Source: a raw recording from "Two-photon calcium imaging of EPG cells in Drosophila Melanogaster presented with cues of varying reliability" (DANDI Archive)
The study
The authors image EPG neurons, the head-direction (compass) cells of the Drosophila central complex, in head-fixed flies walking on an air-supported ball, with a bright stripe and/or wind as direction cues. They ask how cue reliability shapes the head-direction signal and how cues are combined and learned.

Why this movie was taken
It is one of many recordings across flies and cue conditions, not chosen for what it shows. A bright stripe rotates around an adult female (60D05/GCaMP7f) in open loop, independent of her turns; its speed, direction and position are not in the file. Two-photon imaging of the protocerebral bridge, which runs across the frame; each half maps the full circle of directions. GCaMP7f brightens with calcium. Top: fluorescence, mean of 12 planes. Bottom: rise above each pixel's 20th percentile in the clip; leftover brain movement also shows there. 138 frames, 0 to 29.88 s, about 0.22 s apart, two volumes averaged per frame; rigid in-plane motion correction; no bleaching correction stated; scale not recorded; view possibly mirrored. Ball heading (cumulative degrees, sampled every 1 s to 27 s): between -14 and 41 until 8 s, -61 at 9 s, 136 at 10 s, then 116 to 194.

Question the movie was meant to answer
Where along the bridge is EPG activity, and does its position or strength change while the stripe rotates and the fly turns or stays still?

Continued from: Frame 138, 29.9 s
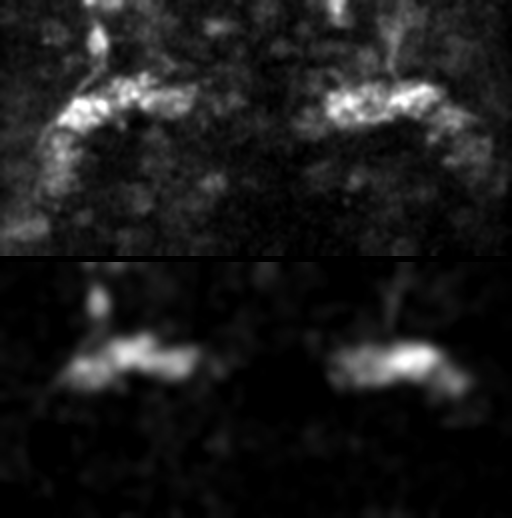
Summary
EPG neurons carry the fly's heading estimate as a calcium bump, copied into both halves of the bridge. In other flies, local excitation and broad inhibition sustain it, while visual and self-motion inputs move it. Here the two copies shifted together throughout, consistent with one shared estimate. The bump began far down one lateral arm and near the opposite half's midline, jumped and returned (1.1–2.2 s), then moved perhaps 135° by 3.5 s. It strengthened at 4.1 s, and partly shifted further at 6.1–6.5 s before retreating. It travelled back to near its start at 8.7–10.0 s. From 10.9 s it mostly swung between this "tip" heading and an intermediate one about 90° away, sometimes with both co-active. Across the clip the visits to the tip recur about every 1.9 s, though some are weak or missing, so a regular outside input, probably the rotating stripe, paces them. The bump was strong at 18.8 s, nearly vanished at 23.1 and 25.5 s, recovered by 26.8 s, and ended strong at the intermediate heading after a brief challenge at 28.8–29.0 s.

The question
The movie answers this partly. EPG activity clearly changes position: lateral arm plus opposite midline at 0 and 9.8 s, more medial plus opposite lateral arm at 6.1 s, and intermediate glomeruli in both halves at 11.3, 18.8 and 29.9 s. It moves without net turning: it shifted at 6.1–6.5 s and swung repeatedly at 14–17 s while ball heading samples stayed within about 1°. The clearest turn-linked move is at 9–10 s, when a 197° ball turn came with a bump shift of perhaps 135–180°. Otherwise second-by-second bump displacement did not follow the ball. Strength also changes, and the weak spells at about 6–8, 14–17 and 22–26 s largely coincide with constant ball heading. Stripe position is not in the file, heading is sampled once per second and forward walking is unknown, so the stripe's role is inferred from the rhythm and stillness is not proved.

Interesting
1. The bump is pulled toward the tip heading about every 1.9 s. In recordings of two other flies under this protocol the bump also cycles about every 1.9 s, and there it mostly travels around the compass; here it usually swings out and back. The rhythm is well supported; that it is the stripe, and that this fly's map is only partly captured by it, is likely but needs logged stripe position, and a recording in darkness to see whether the rhythm disappears.

2. The bump weakened when the ball heading stopped changing and strengthened when it changed again, as at 8–9, 17–19 and 26–27 s. In other flies EPG amplitude rises with rotational speed (PMC9729112). The association is moderate here, appears in three of four other open-loop recordings, and is absent in this fly's other recording. Confidence is moderate; relating bump strength to finely sampled turning and walking, with a calcium-insensitive reference fluorophore, would test it.

3. The strong bump at 4–6 s and at 26.8–28.6 s did not visit the tip when the rhythm predicted it. A strong bump may resist the stripe's pull, because recurrent excitation and inhibition outweigh it. Confidence is low, since there are few examples and the strong bump at 18.8 s was displaced within 0.5 s. Many stripe revolutions sorted by bump strength before each one would test it.

